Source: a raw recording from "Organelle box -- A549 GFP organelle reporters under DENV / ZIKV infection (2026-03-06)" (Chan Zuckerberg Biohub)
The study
Live human lung adenocarcinoma cells (A549), each well carrying one GFP-tagged organelle marker, were imaged in 3D on a spinning-disk confocal. There were four conditions: two uninfected wells, one Dengue-infected and one Zika-infected. With this marker the archive holds 17 uninfected fields (wells A6, B6), 9 Dengue fields (C6) and 8 Zika fields (D6).

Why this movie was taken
It is one uninfected control field (well B6), a comparison for the infected wells; it was not chosen for what it shows and may be uneventful. Left panel: GFP-tagged PEX3, a peroxisome marker, as a maximum projection that may not span the cells' whole depth, reduced in size, gamma 0.7, fixed contrast; the brightest parts can saturate. Right panel: label-free phase of the same field, reconstructed from brightfield, one plane. Scale 0.353 µm per pixel. Only 4 frames, at 0, 6, 12 and 18 h after the first; filming began a few hours after virus was added to the infected wells. Cells can move, divide or detach unseen between frames. Bleaching, drift and focus are not corrected. Fields of one well may overlap.

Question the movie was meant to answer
Without virus, do the amount, brightness and arrangement of the PEX3 signal, and the number and shape of the cells, change or stay the same over 18 h?

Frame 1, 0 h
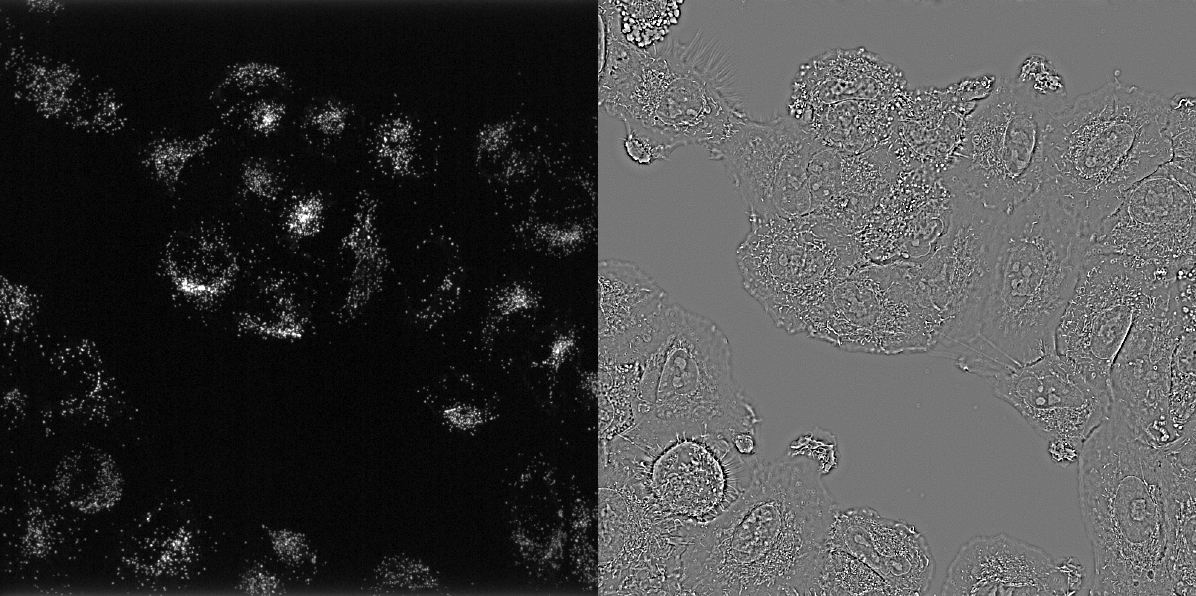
These A549 lung epithelial cells carry GFP on PEX3, a peroxisomal membrane protein that docks PEX19 and so helps insert other proteins into that membrane, which makes each bright punctum roughly one peroxisome or a tight group. Peroxisomes break down very-long-chain fatty acids, help make ether lipids and handle hydrogen peroxide. Their number balances growth and fission against pexophagy, and microtubules spread them through the cytoplasm. They also carry the antiviral adaptor MAVS. In other work dengue and Zika infection lowers peroxisome number; their capsids bind PEX19, although for Zika capsid the loss did not depend on that binding [PMC8874546]. This uninfected field asks how much the population drifts without virus.

At the start, about 31 cells form spread, adherent islands around open substrate, with visible nuclei and nucleoli. Nearly every cell holds many separate puncta, so the peroxisomes are abundant and not merged into a network. Their arrangement varies: some cells have compact clusters, others scattered puncta or perinuclear crescents, and two at the island's edge pack them between nucleus and free margin, perhaps around a microtubule-organizing centre. Brightness differences may reflect reporter expression or cell thickness. One cell has rounded up inside a fringe of retraction fibres, its puncta dispersed around a puncta-poor patch, so it may be entering mitosis. A second rounded, coarsely blebbed cell, cut by the field edge, could be mitotic or dying. Small shrivelled bodies lacking clear PEX3 signal are probably dead-cell remnants, suggesting some background death.

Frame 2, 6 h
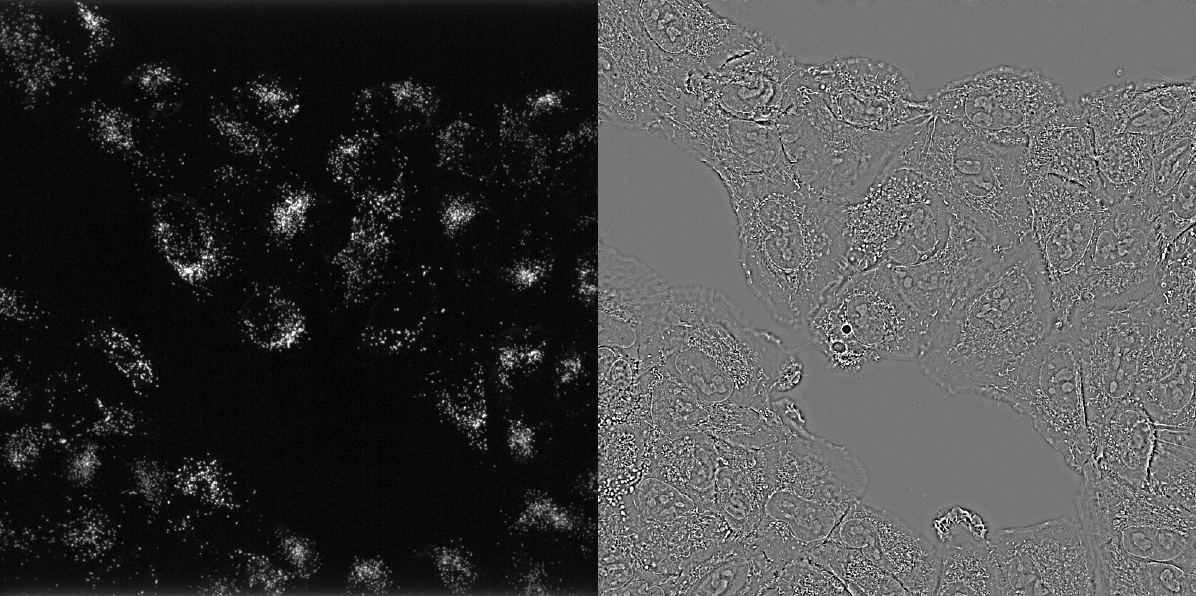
The uninfected epithelium is spreading and becoming more crowded while its peroxisomes stay discrete. The islands have advanced until their margins nearly meet, and open substrate has fallen from about 28% to 21% of the field, probably through lamellipodial spreading plus proliferation. Visible cells rise from about 31 to 43. The rounded cell is gone, and flat, smaller cells with separate PEX3 clusters occupy its neighbourhood. That fits mitosis and respreading, though the division was not seen and migration could also bring in cells.

PEX3 puncta show no fusion or brightening. Resolvable puncta increase by only about a tenth, roughly in step with the covered area, so each of the more numerous cells holds somewhat fewer on average. Division would share out a peroxisome pool in this way before growth and fission replenish it, although hand counts and limited depth make the per-cell figure approximate. Arrangement seems to be partly a stable trait of each cell: a granular cell keeps its compact cluster and an adjoining cell keeps a loose, scattered field, while the same broad neighbour remains sparsely populated, its fewer puncta now gathered along one side of the nucleus. Microtubule transport could cause such repositioning. One edge cell now has round, vacuole-like inclusions, perhaps engulfed debris, yet its peroxisomes remain abundant.

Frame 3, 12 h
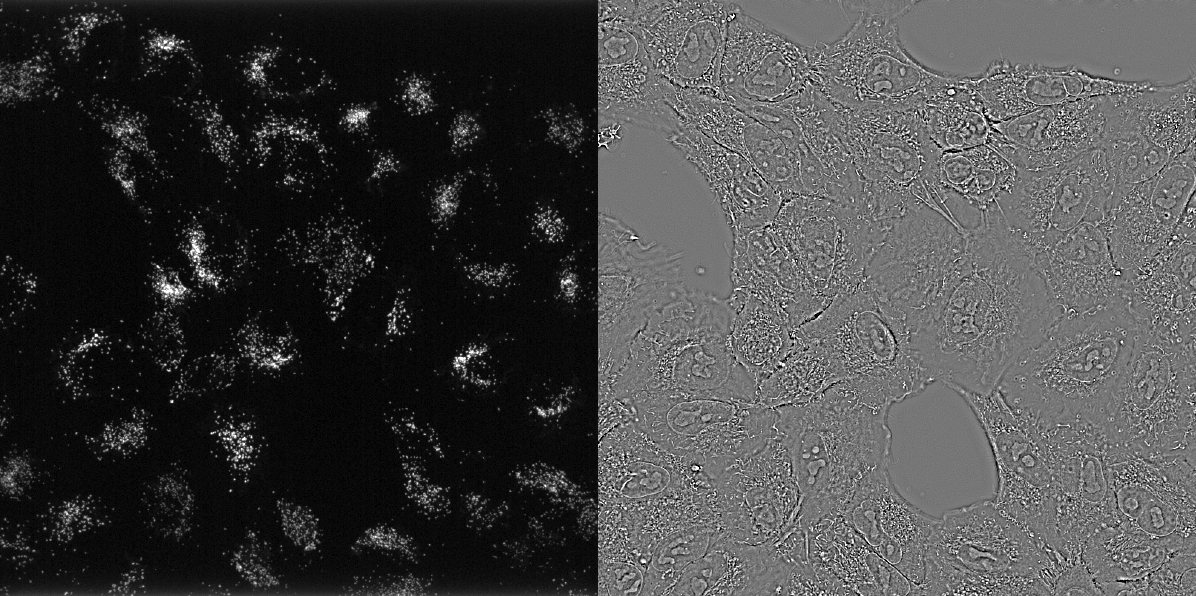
The uninfected cells have joined their islands into a nearly continuous sheet. The channel that separated them has shrunk to an oval gap, about 47 by 37 µm, and a bay, probably through lamellipodial crawling and crowding. The gap's smooth, inward-curved margins suggest actomyosin tension along the free edges, which other epithelia use preferentially where the edge is concave [PMC12527913], though actin is not labelled. Most shrivelled remnants are gone from the former margins, either detached or engulfed, but one small branched fragment remains in the bay.

Peroxisomes remain discrete and abundant, with no fusion or general change in PEX3 brightness. Puncta increase only slightly and cell number barely changes, so the per-cell pool holds steady over this interval. Individual cells keep rearranging within the same range of compact, scattered and crescent patterns, perhaps as microtubules reorient while cells move and pack. The broad, sparsely populated cell, recognisable by its nucleoli, still has few puncta, now beside a different face of its nucleus, so abundance may be more stable than position. The cell with the compact cluster among granules cannot be confidently followed, but what is probably its old neighbour still has a loose, scattered field; arrangement may persist in some cells and not others. Two small, compact adjacent cells near the upper edge, with fibres running from them, could be recent daughters, but no division was seen.

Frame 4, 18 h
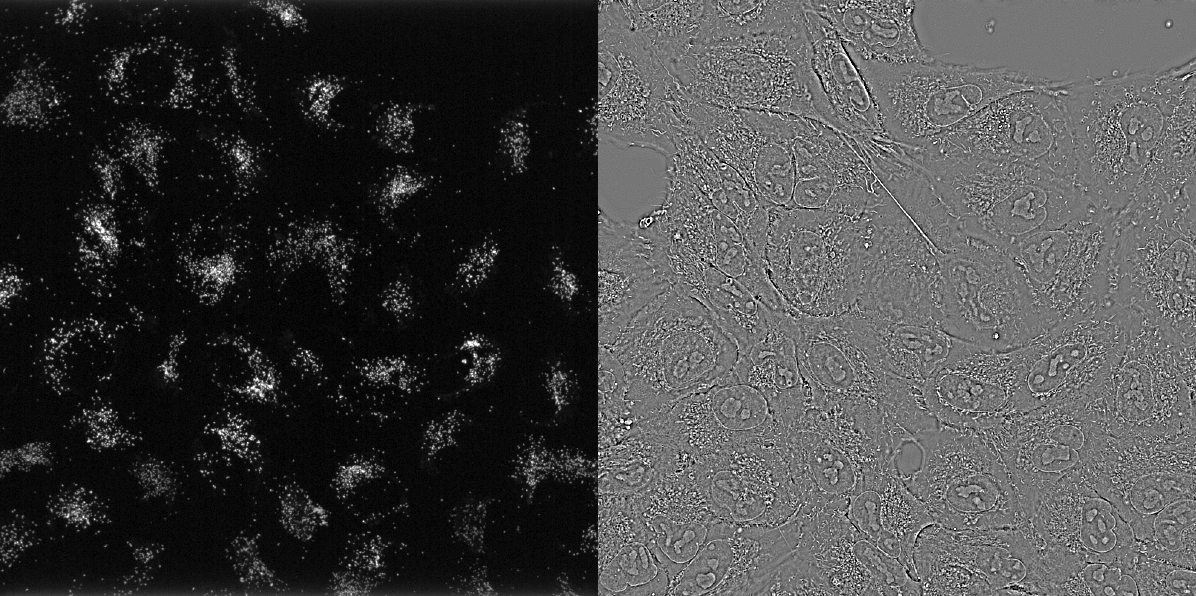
The uninfected cells have almost completed their sheet. The oval gap has been filled, leaving at most a small rimmed oval about 10 µm long that could be its last remnant or a vacuole, and the bay on the other side has shrunk to a notch. Open substrate is down to about 6% of the field, most of it along the upper edge, so closure is uneven. Crawling from the margins, perhaps helped by edge tension and proliferation, could explain this. Near that edge, one cell is now spindle-shaped beside a long, straight fibre, perhaps a retraction fibre or taut cell border; shorter fibres ran through this area at 12 h, so it may be one drawn out as cells moved apart.

Peroxisomes remain discrete and abundant. The two small, compact cells are no longer recognisable, and looser PEX3 clusters lie in flat cells nearby; respreading daughters would fit, as would migration. One central cell's cluster has shifted around its nucleus. Another cell, recognisable by its nucleoli, has moved its main PEX3 cluster from one end of the nucleus to the opposite side, and an unusually bright spot lies over the nucleus, possibly clustered peroxisomes. The broad cell probably still has few puncta, now pocketed in an indented nucleus.

Over 18 h without virus, visible cells rose from about 31 to 47 and puncta by about a third. Puncta per covered area therefore stayed level, while the average per cell fell perhaps a tenth to a fifth, a modest dilution close to counting error.

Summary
These uninfected A549 cells are an adherent epithelium that crawls and probably proliferates toward confluence while keeping a population of discrete peroxisomes. PEX3 sits in the peroxisomal membrane and helps insert other membrane proteins. Peroxisome number reflects growth and fission against pexophagy, and microtubules set position.

At 0 h the cells formed islands around open substrate, with one rounded, possibly premitotic cell, a second rounded cell at the field edge and some shrivelled, probably dead remnants. By 6 h the islands had spread until their margins nearly met, and flat, smaller cells lay where the first rounded one had been. By 12 h the islands had joined around an oval gap. By 18 h that gap had closed to at most a small remnant, and cells were tightly packed, although substrate stayed open along the upper edge. Division probably contributed, but none was seen.

PEX3 puncta stayed discrete throughout. Their grouping changed among compact clusters, scatter and perinuclear crescents, probably through transport as cells moved and packed.

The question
The movie answers this partly. Visible cells rose from about 31 to 47, mostly by 6 h, and became more closely packed and often smaller in spread area; open substrate fell from about 28% to 6% of the field. Total PEX3 signal rose by about a fifth to a quarter and resolvable puncta by about a third. Puncta per covered area therefore stayed level (within about 5%), as did typical punctum brightness, while the average per cell fell by roughly 10–20%, mostly by 6 h. That fits a pool shared out as cells multiply, but it is close to the error of hand counting. Arrangement changes in individual cells but not in one direction, with compact, scattered and crescent patterns at all times. Crowded puncta merge at this resolution, bright parts may saturate, the projection may omit depth, and bleaching could mask a rise. A small per-cell fall is thus possible without virus, and infected fields should be compared per cell and at matched confluence.

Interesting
1. A broad cell, the same one from 0 to 12 h and probably to 18 h, kept few peroxisomes while many neighbours had more, and they changed sides of the nucleus. Another cell moved its main cluster to the opposite side of its nucleus between 12 and 18 h. Abundance may be more stable than position, or the reporter may label the sparse cell weakly. Moderate confidence. Track cells every 10 minutes and co-stain PEX14 or catalase.

2. A granule-rich cell held a compact PEX3 cluster at 0 and 6 h, and could not be followed confidently later. The granules could be lipid droplets, lysosomes or lamellar-body-like organelles, with peroxisomes gathered near them for lipid metabolism. The association is visible in one cell, so its meaning is a guess. Stain neutral lipid and LAMP1, then measure proximity.

3. The oval gap, about 47 by 37 µm with smooth inward-curved margins at 12 h, was nearly closed at 18 h, leaving at most an oval about 10 µm long. Edge tension may have helped crawling and crowding. Closure is clear, but the mechanism is uncertain. Image F-actin and myosin II at short intervals, and compare closure when myosin, Rac/Arp2/3 or proliferation is inhibited.

